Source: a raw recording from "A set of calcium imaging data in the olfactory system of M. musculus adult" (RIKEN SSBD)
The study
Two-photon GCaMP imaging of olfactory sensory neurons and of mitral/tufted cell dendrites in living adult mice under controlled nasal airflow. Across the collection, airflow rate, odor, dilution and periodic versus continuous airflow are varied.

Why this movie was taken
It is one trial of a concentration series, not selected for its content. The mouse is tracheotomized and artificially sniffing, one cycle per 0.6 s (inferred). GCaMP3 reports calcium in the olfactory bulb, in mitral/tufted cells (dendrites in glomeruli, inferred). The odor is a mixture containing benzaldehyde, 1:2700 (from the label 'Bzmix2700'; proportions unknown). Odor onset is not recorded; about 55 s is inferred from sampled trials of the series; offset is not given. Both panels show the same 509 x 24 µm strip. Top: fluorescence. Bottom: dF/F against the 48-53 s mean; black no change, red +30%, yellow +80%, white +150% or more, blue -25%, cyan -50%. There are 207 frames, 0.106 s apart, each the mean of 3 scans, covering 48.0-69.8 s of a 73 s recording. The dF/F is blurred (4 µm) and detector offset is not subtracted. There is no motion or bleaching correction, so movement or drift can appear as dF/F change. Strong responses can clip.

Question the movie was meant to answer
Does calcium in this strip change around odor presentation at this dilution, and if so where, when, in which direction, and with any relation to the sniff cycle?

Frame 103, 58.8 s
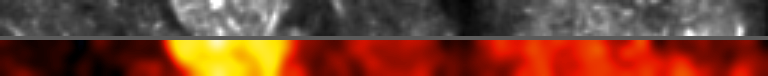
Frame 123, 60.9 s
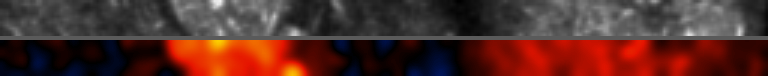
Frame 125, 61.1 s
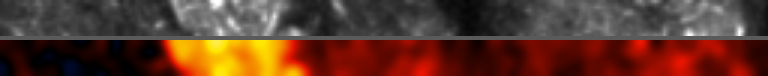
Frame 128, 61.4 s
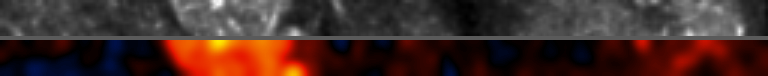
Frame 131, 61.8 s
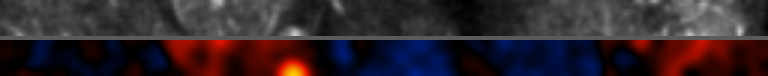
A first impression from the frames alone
Juxtaglomerular-like body integrates slowly over the odor and keeps rising after the glomerulus empties. Frames: the body emerges near 58 s, ramps to about +60-65% by 61 s with little sniff swing, and climbs to about +85-90% near 63.9 s, after the adjacent tufts returned to baseline by 62.2 s. It is still about +40% at 69.8 s. Its time course resembles neither the cycling tufts nor the suppressed tufts beyond the gap. Inference: a periglomerular, external tufted or glial cell integrating many inhalations, with a further boost at odor offset (perhaps disinhibition). It could carry a trace of a recent odor for seconds.

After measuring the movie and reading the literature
A slow cell keeps glowing after odor ends
Beside a smell-processing cluster in one mouse's brain, one cell-sized spot starts brightening about two seconds after the odor arrives, peaks around or after the odor ends and stays bright for seconds, in all three trials examined.

What is claimed is narrow: one body, in one mouse, brightens late and outlasts the odor in three of three trials. What kind of cell it is, and why it does so, is untested; no blank-air trial, marker or varied odor duration was available.

The spot is real. It lies at the strip margin, in the gap beside the rounded glomerulus, and is dimly visible before the odor. It brightens where it sits, with in-plane shifts below 0.3 um in this trial and no saturation. Three-scan averaging and display scaling cannot create a seconds-long ramp, though the strip edge cuts the body and the excerpt ends before it recovers.

It begins to climb near 56.75 s, about 1.7 s after the neighbouring dendrites, peaks at 63.9 s and holds a plateau around 66-68 s. A small early rise before 57 s is probably neuropil but is not excluded. The adjacent dendrites respond at once, follow sniffs, fall to baseline near 62 s, then rebound modestly. The body's sniff modulation is weak but present: about one fifth of theirs during the odor and half of it afterwards.

Onset repeats at 56.9 s (valeraldehyde mixture) and 57.1 s (benzaldehyde at three times the concentration), with peaks at 62.0 and 63.2 s. It is the strongest late-climbing spot in all three strips, clearly in two and modestly above background in the valeraldehyde trial. Late courses differ: a plateau, two humps, and a fall after about 66 s. Only in the main trial does the body rise while the adjacent glomerulus is empty.

'Slow and outlasting' is therefore seen. 'Integrates inhalations' came out against: an integrator fitted here predicts the other trials poorly. A second quickening near presumed offset occurs in three of three, but offset is unrecorded and disinhibition is untested. No neighbouring glomerulus relates consistently to the body. The main trial's plateau argues for maintained calcium; the late fall at 1:900 could be indicator kinetics.

If the indicator is confined to mitral/tufted cells, a tufted soma is likeliest; an interneuron or glial cell remains possible. The nearest paper, PMC4219419, already reports slow climbing responses in glomerular-layer interneurons and mitral cells, while its tufted cells were fast and without off responses. OFF cells and late-peaking glomerular signals are also published. What remains new is the two-second delay with long outlasting in one repeatable body, interesting chiefly if it proves tufted. The source paper could not be read.

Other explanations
1. Periglomerular or short-axon neuron, if expression is not restricted (about 25%). For: slow rise and decay published for such cells. Against: inferred expression; those cells usually start within 0.5 s and rarely show off responses.
2. Astrocyte or other glia (about 18%). For: seconds-long delay, long tail; astrocyte responses to 10 s odors cited in a check. Against: inferred expression, large amplitude, weak sniff modulation (which residual neuropil could fake). Not tested.
3. Movement or focus change (about 4%). Against: visible at baseline, sub-micron in-plane drift, repeats in three trials. Axial motion not measured; a stimulus-locked axial shift is unlikely because neighbours show no matching change.
4. Neuropil bleed (about 2%) for the late ramp. Against: onset and peak survive every weight and ring. It may explain the early +0.1-0.2.
5. Display, averaging or excerpting (under 1%). Three-scan means (0.1 s) and light smoothing cannot make a ramp of seconds; it is in the gray panel without dF/F scaling. The excerpt hides the recovery after 69.8 s and the strip crops the cell, so tail length and size are incomplete.

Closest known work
Nearest: PMC4219419 (Adam 2014; opened). During 15 s odors, many glomerular-layer interneurons and mitral cells rise and decay slowly or climb throughout; tufted cells peak fast, and no off responses were seen in almost 1000 eTC-odor pairs. Same: slow climbing somatic calcium. Left as new: one body with an onset delayed about 2 s (most interneurons there began within 0.5 s; mitral cells 0.5-2 s or later) and elevation lasting well beyond the odor, possibly in a tufted cell (identity not shown).

PMC6397951 (Homma 2019; opened): wide-field glomerular signals peaking long after offset, and juxtaglomerular somata without visible breathing coupling. Differs: pan-neuronal expression; the late peaks are wide-field.

PMC3578271 (2013; opened): juxtaglomerular OFF cells following odor offset when duration is changed. Differs: this body starts during the odor.

PMC8059884 (opened): facilitating glutamate and tuft calcium, slow returns after offset; tufted somata there track their glomerulus. Differs: this body does not track the adjacent tuft.

PMC6597857 (opened): prolonged mitral excitation outlasting sensory input; little sign of delayed PG/SA responses.

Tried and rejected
- Movement into the strip: rejected in plane; axial motion untested.
- Neuropil bleed for the late ramp: rejected with weights 0-1 and three rings; not rejected for the small early component.
- Leaky integration: fits one trial, fails to transfer.
- Antagonism or drive by a neighbouring glomerulus (body derivative against its signal): signs differ between trials (tuft 0.08, -0.66, 0.66; right 0.02, -0.86, 0.94), rejected.
- 'No sniff modulation': rejected; it is weak but above noise in the main and 1:900 trials.
- Passive indicator decay: rejected for the main trial's plateau, not for the late fall in Bzmix900.
- Concentration dependence: two benzaldehyde dilutions, no repeats, not testable.

